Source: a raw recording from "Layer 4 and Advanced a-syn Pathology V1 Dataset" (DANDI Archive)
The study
Alpha-synuclein preformed fibrils, which seed Lewy-like aggregates, were injected into mouse primary visual cortex (V1), and neuronal calcium was imaged there in vivo: layer 4 at 3-6 months after injection, and a separate line at a later stage. The files do not say whether this mouse got fibrils or was a control.

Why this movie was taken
It is one of many runs collected to follow V1 activity, not chosen for its content. It is a visual stimulation run (labelled DG, read as drifting gratings) at 4 months in a live Scnn1a-Cre:GCaMP8s mouse; stimulus times are not stored. Two-photon imaging of GCaMP8s, mainly in layer 4 excitatory neurons; it brightens when they fire and does not label aggregates. Left: fluorescence, fixed contrast. Right: same field, dF/F against each pixel's 30th percentile in the clip, black 0% to white +109%; fine speckle is noise and embossed edges are tissue motion. Raw rate 10 Hz, 4 frames averaged, so 0.4 s per frame; 150 frames, 0-59.6 s of clip time, cut from a longer run (raw frames 126-725 of 1500). Frames were rigidly aligned and smoothed; averaging blurs fast events. No bleaching correction. Spatial scale not recorded; the picture may be rotated or mirrored.

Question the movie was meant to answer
Which cells in this field change in calcium signal during the run, when, and are any changes shared between cells?

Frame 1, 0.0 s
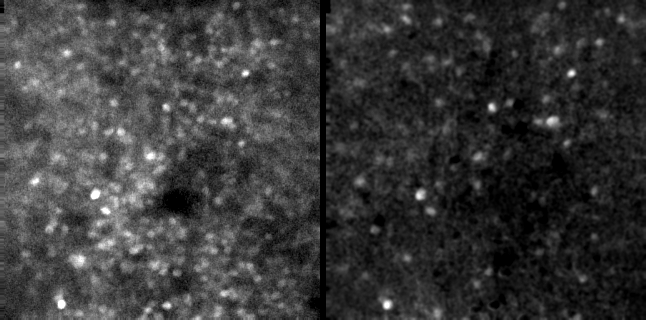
The field is a sheet of layer 4 excitatory neurons in the primary visual cortex of a live mouse, seen as scattered small cell bodies in a hazy mesh of their dendrites and axons. These cells are a main cortical target of visual thalamic input, which they amplify through local recurrent connections under tight inhibition. When one spikes, calcium enters through voltage-gated channels and binds GCaMP8s. The signal rises quickly and fades as calcium is cleared, so it reports recent firing. In mouse V1 many such neurons prefer particular grating orientations or directions, so a given grating should recruit a subset. The run asks which cells fire, when, and whether they fire together; whether this mouse carries fibril-seeded pathology is unknown.

At this moment activity is sparse. About half a dozen cells stand well above their own baseline, including a closely spaced pair in the close-up, while most neurons and the neuropil are only modestly raised. The brightest is a neuron near the lower edge, nearly double its baseline, so it has probably just been firing strongly. The unlabelled dark patch near the centre is probably a blood vessel. Since the clip starts mid-run, these cells may be responding to a grating or firing spontaneously.

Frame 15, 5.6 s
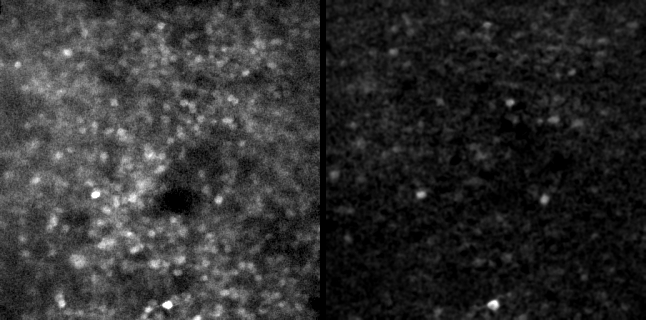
Activity has passed from one sparse set of layer 4 cells to another, around one weak, brief rise shared by the neuropil. Most cells active at the start fade within about 2-4 s, including the lowest bright cell near the field edge. Calcium is probably being extruded and pumped into stores as spiking slows.

The close pair separates: the smaller partner fades, while its neighbour dips near 2.4 s, brightens again from 2.8 s, is still strong at 4.0 s, then weakens. GCaMP8s usually decays too fast for one brief burst to explain this, so that neuron probably fired again. The neuropil rises across the field at 2.8-3.2 s, when a cell far to the left also flares, and is low again by 4.0 s. Later, a cell beside the presumed vessel switches on by 4.8 s, and one at the lower edge strengthens through 5.6 s.

The turnover could reflect a changed grating recruiting differently tuned cells or spontaneous firing; the neuropil rise hints at some common input, though it carried few of the bright cells with it.

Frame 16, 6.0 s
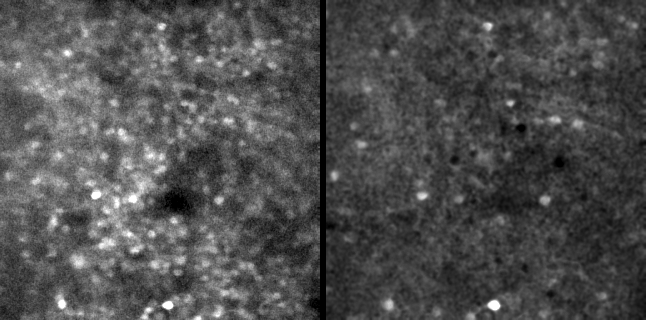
The layer 4 network now produces its first strong shared event: within one 0.4 s step, the neuropil brightens by nearly a fifth across almost the whole field while a scattered set of neurons rises with it. Cells near the top, along the left side and near the lower edge strengthen together, and the already active lower-edge neuron climbs further. To one side, two neighbouring cell bodies brighten along with a thin process, probably a dendrite or axon carrying the same calcium signal.

The diffuse rise probably sums calcium in many fine dendrites and axons, driven by a common input such as grating onset or a change in arousal; without stimulus times these cannot be separated. Several round, cell-sized spots stay dark because those neurons sit below their own baseline while the tissue around them rises, so some neurons apparently did not join. The rise is larger where the tissue is brighter and small in the core of the presumed vessel, which argues against stray screen light as the whole cause, although a small focus shift could add to the change.

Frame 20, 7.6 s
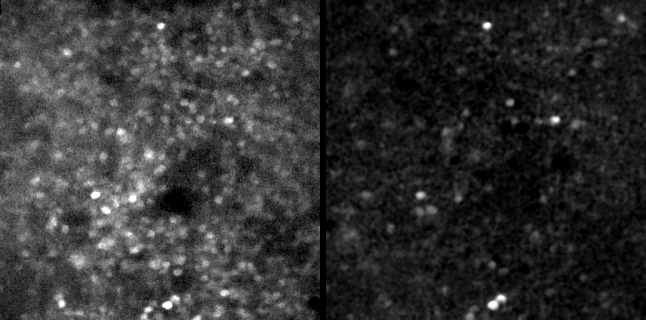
The shared event breaks up into a longer-lasting response in a few layer 4 cells. The neuropil signal eases from 6.8 s, then drops across most of the field between 7.2 and 7.6 s, while several cell bodies stay bright. The common drive has probably waned, and fine processes, with their high surface-to-volume ratio, can clear calcium quickly. The cells still bright are probably still spiking, although a slight focus shift could add to the abrupt diffuse drop.

The cells follow different time courses. The top cell and one of the two neurons beside the thin process rise sharply by 6.4 s and stay high. The lower-edge neuron is joined by its immediate neighbour, faint at 6.4 s and strong from 6.8 s. Meanwhile the cells beside the presumed vessel and at the left edge fade, and two others to the left of the vessel emerge by 7.2-7.6 s. This staggered recruitment could reflect different tuning or local recurrent excitation; proximity alone does not show that neighbours are connected.

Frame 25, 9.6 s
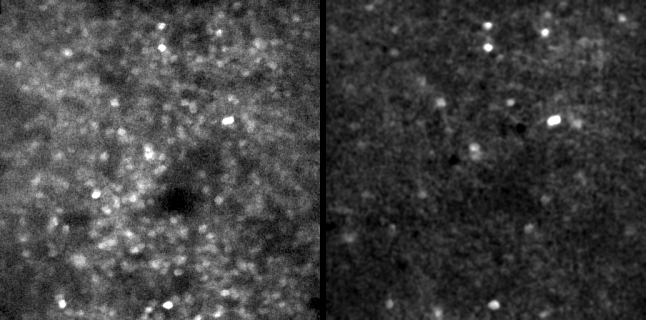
The layer 4 network first winds down, then starts a second strong shared event with a partly different set of neurons. Through 8.8 s the neuropil falls close to baseline and the cells left of the presumed vessel fade. The lower-edge neuron stays bright as its neighbour dims, and one cell on the vessel's other side peaks near 8.8 s, so firing can be out of step with the population.

By 9.2 s the neuropil rises again across most of the field, about 3 s after the first strong rise. The top cell and the neuron beside the thin process brighten again; the latter's signal widens, perhaps because an adjoining cell joins. Two neurons near the top and a few above the vessel are recruited, strengthening through 9.6 s, while the lower-edge neuron gains little.

This mix of repeat and new responders fits a different grating reaching differently tuned cells, but spontaneous activity or arousal remains possible. The small dark spots keep the same places as in the first strong rise and include neurons still below their own baseline, so they are further cells that do not join rather than signs of movement.

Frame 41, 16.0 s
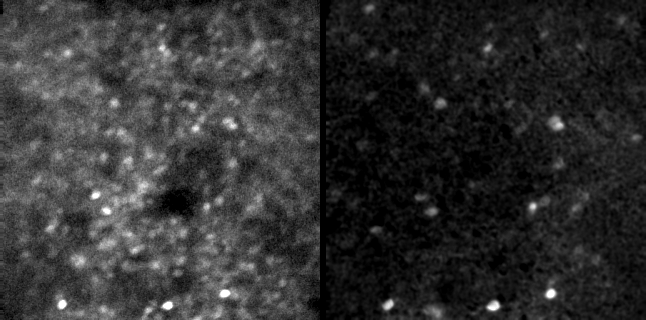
The second shared event becomes prolonged firing in a subset of layer 4 cells, while other neurons take turns. The neuron beside the thin process and the upper neurons stay raised for about 5 s, far longer than GCaMP8s holds the calcium of one brief burst, so they probably keep spiking. The lower of the top two seems to dim at 11.6 s and recover, but it only follows the neuropil, which dips and recovers around it; its contrast against that surround hardly changes. Left of the presumed vessel, one cell peaks near 11.6 s and its neighbour near 14.0 s; a cell in the upper corner flares only around 12.8 s. Such offsets argue against one uniform drive and could reflect changing gratings or local recurrent and inhibitory dynamics.

By 16.0 s the neuropil and most upper cells have fallen, yet two lower-edge neurons that strengthened over this interval remain bright alongside the persistently active one. Waning drive probably contributes, but fine detail drops by about 15% from 14.8 s and the cell pattern rearranges, so the imaged plane has probably shifted. That shift may also explain why the signal beside the thin process now resolves into two bodies, consistent with an adjoining cell.

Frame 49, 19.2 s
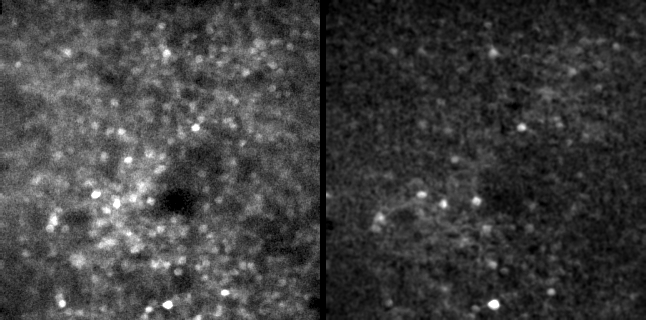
The layer 4 network falls quiet, then starts a third broad event centred on a different group of cells. Two neurons up and to the left of the presumed vessel appear at 16.4 s, though focus returning from the earlier blur may account for part of this. They then fade slowly while the neuropil sinks to its lowest level at 17.6-18.0 s. The outer two of the three bright lower-edge neurons also decline, probably because calcium is cleared as their spiking slows, but the neuron just above the vessel stays active throughout.

By 18.8 s the neuropil has risen again, most clearly left of the vessel. One neuron there is already bright, and by 19.2 s others strengthen, including one against the vessel. The middle lower-edge neuron also climbs again. A faint curved process between active cells may be a neurite filling with calcium, but it does not show a connection. This clustering suggests locally shared input or recurrent excitation, with a grating or arousal change still possible triggers.

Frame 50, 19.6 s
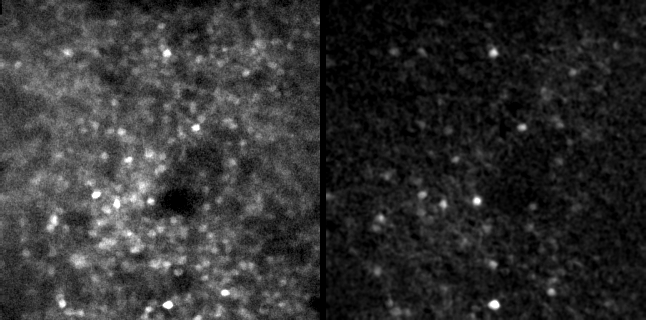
The third shared event is already breaking up, with the layer 4 cells diverging within a single 0.4 s step. The neuropil falls across most of the field and the faint curved process disappears into it, while the neuron against the presumed vessel and the top cell both brighten. These two are probably still adding spikes as the common drive wanes. The two bright cells farther left of the vessel and the pair beyond them dim, so the local cluster does not act as one unit even if it shares input.

The lower-edge neuron stays strong and the one above the vessel weakens only slightly. Fine neurites can clear calcium quickly, but a drop this abrupt and widespread could also include a slight focus shift; that would not easily explain neurons changing in opposite directions. Broad neuropil falls near 4.0, 7.6, 11.6, 16.0 and now 19.6 s lie about 4 s apart. Such regular spacing is what a repeating visual stimulus would produce, although this clip stores no stimulus times.

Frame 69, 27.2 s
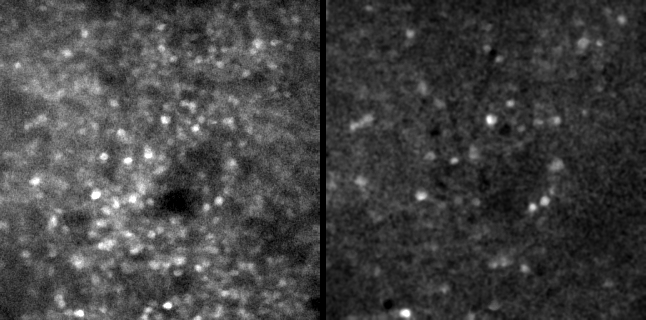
The third event dies away into staggered single-cell firing, then the layer 4 network starts a fourth broad rise. The neuropil is near its floor at 20.8 s and recovers only in modest steps, the clearest at 22.4 s. The neuron against the presumed vessel fades over about 5 s, while one cell up and to its left peaks at 23.2 s and a leftward neighbour, faint at 22.0 s, brightens again, implying renewed spiking. The persistent lower-edge neuron finally falls to near baseline, and the long-active neuron above the vessel fades after 24.8 s, perhaps through loss of drive, adaptation or inhibition.

By 27.2 s the neuropil has risen almost everywhere with another largely new set: a second neuron above the vessel, a pair on its far side (one already raised at 26.0 s) and a short elongated segment farther left, probably neurite. New input is plausible. Dark spots, including one at the top cell's position, mostly mark neurons below their own baseline while the surrounding neuropil rises, though a small focus shift may still create some apparent gains and losses.

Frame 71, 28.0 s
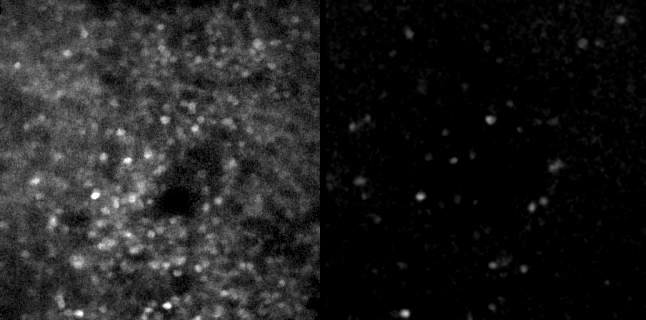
The fourth shared event collapses, leaving a few layer 4 neurons above baseline. The neuropil eases by 27.6 s, then within 0.4 s falls to or below baseline almost everywhere. Raw fluorescence drops by about 15% in every part of the field, in proportion to how bright the tissue already was. Added screen light would instead change all areas by a similar amount, so waning drive and calcium clearance fit better, although so even a drop could include a change in excitation or focus. Like the earlier falls near 4.0, 7.6, 11.6, 16.0 and 19.6 s, it ends at a multiple of about 4 s, which favours a repeating stimulus.

Cell-specific activity is more secure: the neuron above the vessel, one to its left and a lower-edge neuron still stand out after the background falls, so calcium remains raised there, though continued spiking is not proven. In the pair beyond the vessel, one partner dims first, by 27.6 s, suggesting separate firing. The elongated segment resolves into two spots, so it may be two small cell bodies rather than a neurite.

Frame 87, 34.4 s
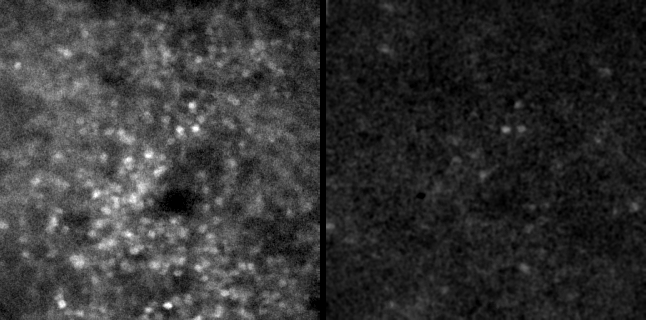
The layer 4 network quiets, then a compact group of neurons above the presumed vessel fires together. Through 30.0 s the cells left over from the fourth event fade as calcium is cleared, while one cell on the vessel's far side brightens with the neuropil near its floor, so it fires out of step.

At 30.8 s two adjacent neurons brighten strongly together; the one nearer the vessel's far side is the long-active neuron that had faded near 27 s. A third just beyond them is weak at first and strong by 31.6 s. The neuropil rises modestly and then collapses by 32.4 s, yet the trio stays bright and fades only slowly to 34.4 s. This outlasting suggests repeated spiking, perhaps from shared tuning or common input; coupling between them is not shown.

At 34.4 s the neuropil jumps by about 20% across the field without a clear new group of cells. No sideways tissue shift accompanies either rise, so movement is a poor explanation for them. A previously bright neuron left of the vessel reads below baseline because it has been fading since about 29 s while the tissue around it now rises, so it simply does not join. A common input, from the stimulus or from arousal, could raise neuropil calcium in this way.

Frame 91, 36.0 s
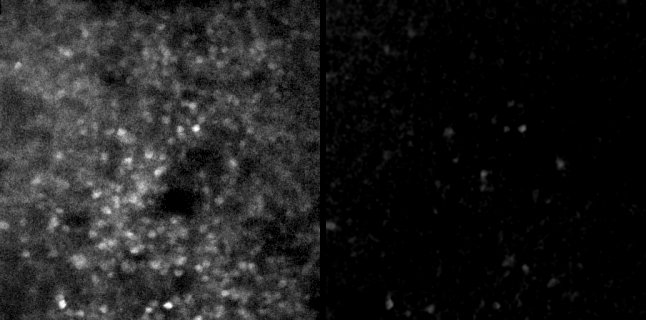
The diffuse rise fades and the layer 4 trio splits up, with single neurons taking over. The neuropil eases from 34.8 s and reaches its floor at 36.0 s. Within the trio, the neuron nearer the vessel's far side brightens to a peak near 35.2 s while its close partner and the third cell dim. It therefore probably fired again on its own, so shared drive recruited the three without keeping them locked together.

Other neurons join in sequence: one beside the presumed vessel and one on its far side by 34.8 s, a lower-edge cell that flares at 35.2 s and has largely faded by 36.0 s, and one farther up and left from 35.6 s. Such staggering fits different tuning or spontaneous firing better than one common input. The signal beside the vessel lengthens, then resolves into two spots, perhaps an adjoining cell joining, though the abrupt final dimming hints at a focus shift.

The neuron left of the vessel that read below baseline stays dim throughout. It stops looking like a dark spot only because the neuropil around it falls, so it has not recovered.

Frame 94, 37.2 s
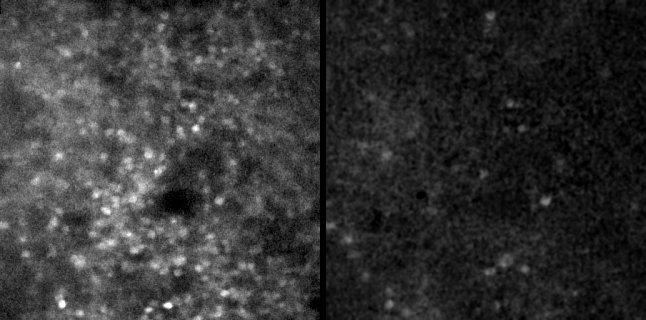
The layer 4 network stays quiet for about a second, then begins another broad rise. The neuropil remains near its floor through 36.8 s while the neuron farther up and left, the pair beside the presumed vessel and the one higher on its far side fade, probably as spiking stops and calcium is cleared. One cell near the lower left is already raised by 36.8 s, ahead of the population.

Within the next 0.4 s the diffuse signal lifts almost everywhere. A different neuron on the vessel's far side switches on sharply, as do a top cell and one to the left, while a lower cluster strengthens. Just beside the trio's third cell a separate neuron brightens, while the third cell itself stays weak and the once bright trio member is dimmer than at its peak. Close neighbours therefore fire separately.

Broad rises near 30.8, 34.4 and 37.2 s and falls ending near 28.0 and 36.0 s fit the roughly 4-s rhythm seen earlier, though not exactly, as a repeating stimulus with varying response times might give. The neuron left of the vessel again reads below baseline as the tissue around it rises, so it still does not join.

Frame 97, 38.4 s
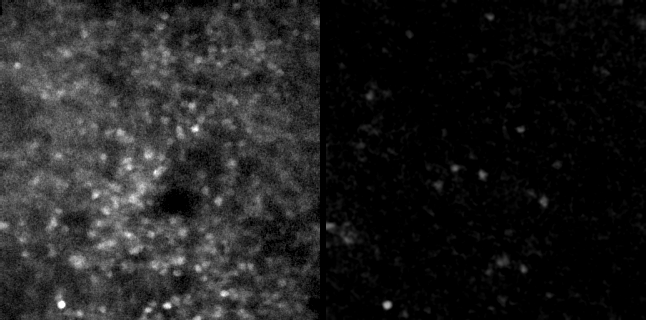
The third broad rise since 30 s is brief: the layer 4 neuropil stays raised at 37.6 s, then falls toward its floor by 38.4 s, leaving a small set of neurons above baseline. One lower-edge neuron, only moderately raised at 37.2 s, climbs sharply by 37.6 s and is still strong at 38.4 s, so it has probably kept spiking as the population drive waned. Three cells left of the presumed vessel, including one close against it, also emerge by 37.6-38.0 s and outlast the diffuse signal, as does a neuron in the upper left.

Early responders go the other way. The top cell, the left cell and the vessel's far-side neuron weaken. The neuron beside the trio's third cell fades to near baseline while the trio member nearest the vessel's far side persists, again showing separate firing. Such handover fits different tuning or response delays.

The tissue does shift slightly sideways at 37.6-38.0 s, so movement may shape some of these small changes. It does not explain why the lower-edge neuron brightens and stays bright while its background is first steady and then falls.

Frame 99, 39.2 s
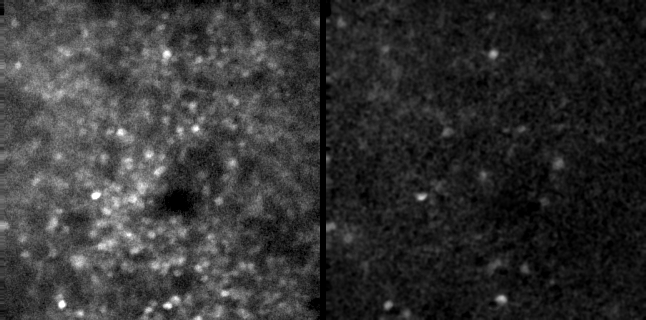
The layer 4 network launches another broad rise with a largely new set of neurons. The neuropil lifts almost everywhere by 38.8 s and stays raised at 39.2 s, while cells join in steps. One near the lower edge is up by 38.8 s and strengthens. The neuron left of the presumed vessel that had stayed below baseline since about 34 s now goes from faint to strong by 39.2 s, when a top cell also switches on sharply. A far-side neuron climbs more gradually. These graded onsets probably reflect differing tuning or spike latency under shared input.

The earlier group declines as calcium is cleared: the sustained lower-edge neuron weakens, as do the three cells left of the vessel, one already lost by 38.8 s.

This rise follows the last by only about 1.6 s, so not every rise keeps the roughly 4-s rhythm; grating onset and offset responses could each contribute, or some rises may be spontaneous. The tissue shifts sideways only at 39.2 s, after the diffuse rise began, so movement alone is a poor explanation.

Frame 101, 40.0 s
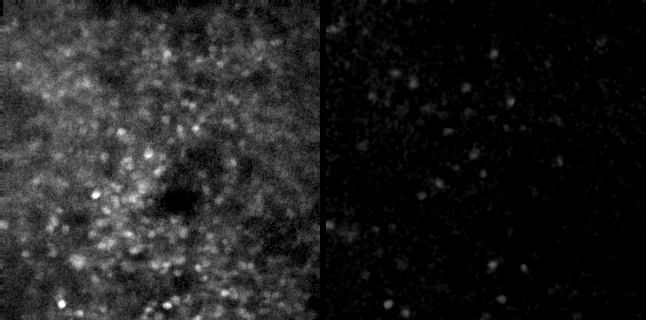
The shared rise ends abruptly, and the layer 4 cells that led it are already on their way down before the population falls. The top cell, the neuron left of the presumed vessel and the lower-edge neuron all weaken by 39.6 s, while the neuropil is still raised, and dim further by 40.0 s. This suggests brief bursts followed by calcium clearance, perhaps with inhibition cutting spiking short.

Other neurons join later. A cell just up and left of the vessel, absent at 39.2 s, appears at 39.6 s and persists, as does one in the upper left, while a neighbour farther above the vessel peaks at 39.6 s and fades. Two cells above the lower-edge neuron also strengthen at 39.6 s.

By 40.0 s the neuropil reads at or below baseline almost everywhere. Raw fluorescence drops about 12% throughout the field and most in the brightest tissue, as at 28.0 s, so added light is an unlikely cause, though excitation or focus could contribute. Falls ending at 28.0, 36.0 and now 40.0 s again sit close to multiples of 4 s, in keeping with a repeating drive. Several faint upper-left cells now stand out, but some may simply be unmasked by the darker background rather than newly firing.

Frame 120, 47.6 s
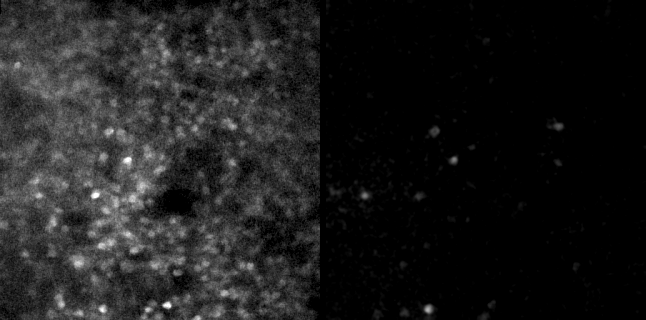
The layer 4 network drops into its deepest trough so far, then passes through three diffuse rises that recall a partly repeating set of cells. By 41.2 s nearly every cell and the neuropil read at or below baseline. Raw fluorescence darkens too, so an excitation or focus change may deepen a real lull.

The neuropil is raised at 42.0-43.2 s, low at 43.6-44.4 s, briefly raised at 45.2 s, and raised again at 46.4-47.2 s, each time mainly toward the left or centre. The neuron just up and left of the presumed vessel reappears with the first rise, is nearly lost at 44.0 s and returns much stronger at 45.2 s; two neurons farther above and beyond the vessel come and go with it. Such repeated recruitment suggests that these cells share a drive, perhaps a similar grating or spontaneous input. All three were also active in the clip's first 16 s, so a partial return of that imaged plane could contribute.

By 47.6 s the neuropil has collapsed, again close to a multiple of 4 s, and that neuron is gone. Two others to its left, one farther left and a lower-edge cell stand out, most having already peaked at about 47 s. The upper field is only slightly blurrier, so focus probably explains little of this handover.

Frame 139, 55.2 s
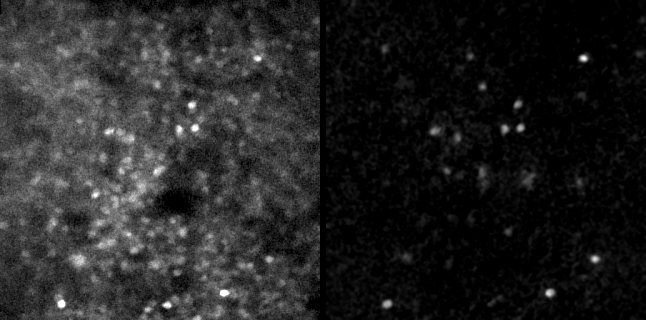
A compact group of three layer 4 neurons above the presumed vessel, the same trio that was active near 31 s, now fires through one of the longest episodes in the clip, while cells farther away join later. The left neuron of the close pair leads, rising from 48.4 s as the cells left over at 47.6 s fade. The right partner follows at 49.6 s and stays dimmer until it slightly outshines the fading left one by 55.2 s. The cell beyond the pair is faint at 50.0 s, switches on sharply at 50.4 s and peaks near 53.2 s.

These unequal onsets imply separate firing, and they continue after focus has steadied. At 54.0 s the trio stays bright although the neuropil is as low as at any time so far, and seconds-long signals in GCaMP8s suggest repeated spiking, perhaps under shared tuning or local recurrent excitation.

A lower-left cell brightens from 50.4 s and a top cell switches on at about 51.6 s; both keep climbing. Two cells at the lower right follow from about 54 s and are strong by 55.2 s. As the neuropil recovers after 54.0 s, activity is spread across the field, fitting wider recruitment, though its trigger is unknown.

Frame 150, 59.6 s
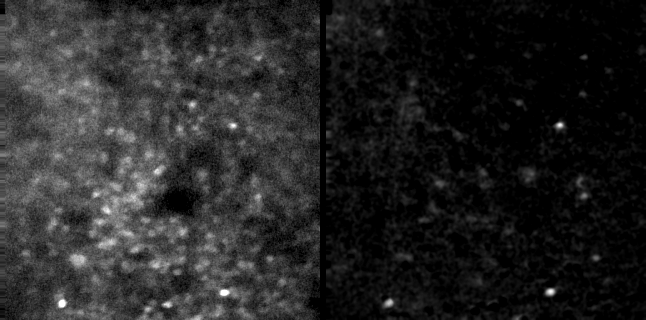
The layer 4 network winds down from its long episode, then ends the clip on one more diffuse rise with a different neuron taking over. As the neuropil falls by 56.0 s, the trio fades unevenly: the right partner drops within about a second and the left one declines over about 3 s, while the third cell holds steady until 58.8 s and fades only at the end. The top cell also lasts to about 58 s before it fades. The lower-edge neuron on the right instead strengthens through 57.6 s with the neuropil near its floor, implying continued spiking out of step with the population.

The neuropil lifts by 58.0 s and stays up to 58.8 s, most strongly in the upper left, where a corner cell also brightens. A neuron up on the vessel's far side is absent at 58.4 s, faint at 58.8 s and strong from 59.2 s, while by 59.6 s the neuropil has dropped except toward the upper left. The tissue shifts sideways at 59.2-59.6 s, which could shape the haze, but the neuron began to brighten before that shift. Shared input thus seems to recruit changing subsets, its trigger still unknown.

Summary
Layer 4 excitatory neurons in V1 receive visual thalamic input, amplify it through recurrent connections and are held in check by inhibition. Spiking lets in calcium, which GCaMP8s reports. Here, small, changing sets of cells were active, punctuated by diffuse neuropil rises. A sparse set faded from 0 s around a weak rise at 3.2 s, then strong rises began near 6, 9, 19 and 27 s. The second grew into about 5 s of sustained firing, leaving three bright lower-edge neurons at 16 s, when the imaged plane also shifted. Single cells often outlasted the neuropil, as in the remnant at 28.0 s. A trio above the presumed vessel fired from 30.8 s. Brief rises followed until 39.2 s, when partly new cells led. After a deep trough at 41.2 s, three rises recalled some earlier cells, and the same trio fired again from about 48 to 57 s. By 59.6 s a far-side neuron and two lower-edge cells stood out. The diffuse signal carries a 4-s rhythm, so a repeating visual stimulus probably supplies part of the common drive.

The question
Partly answered. The movie shows many cell bodies changing, and when. Of the lower-edge neurons, the leftmost of the bright three at 16.0 s is also raised at 0.0, 39.2 and 59.6 s but low at 28.0 s, while the rightmost is bright at 16.0 and 59.6 s. Some changes are shared: cells rise with the neuropil at 6.0, 9.2 and 18.8 s, and the trio is active together near 31 and 54 s. Members then diverge, so sharing is incomplete. Neuropil falls tend to end near multiples of 4 s, and this cycle accounts for about a third of the fast diffuse variation. The same cycle appears in three other grating runs of the dataset, including two other mice, and not in two spontaneous runs. The diffuse changes scale with tissue brightness, so added screen light is unlikely to explain them, but focus or excitation changes could alter their size. Without stimulus times, no cell can be assigned a tuning or a proven visual response, and pathology cannot be judged.

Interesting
1. The trio above the vessel was active together twice, with unequal onsets, and one member had also fired alone from about 16 to 26 s. It could share tuning or recurrent input. Confidence is high that the same cells recur, low about the cause. Correlate their traces across the full run after subtracting neuropil, then map their tuning and stimulate one cell optically while recording the others.

2. Some neurons stayed bright for seconds after the neuropil fell, including the trio at 54 s and the right lower-edge cell through 57.6 s. This could mean sustained spiking, or unusually slow calcium clearance. Confidence is moderate that it is cellular. Targeted electrical recording during imaging would separate the two.

3. The neuropil keeps a 4-s rhythm while the bright cells change from one rise to the next. In layer 2/3 of mouse V1, neuropil responses to gratings were more reliable than those of nearby cell bodies [PMC5519560], which would fit a grating cycle here. Most rises came without a sideways tissue shift, so movement is a weak explanation. Confidence is moderate that the rhythm is stimulus-driven. Recover the stimulus log, align every run to grating onset, and record running and pupil size to separate arousal.

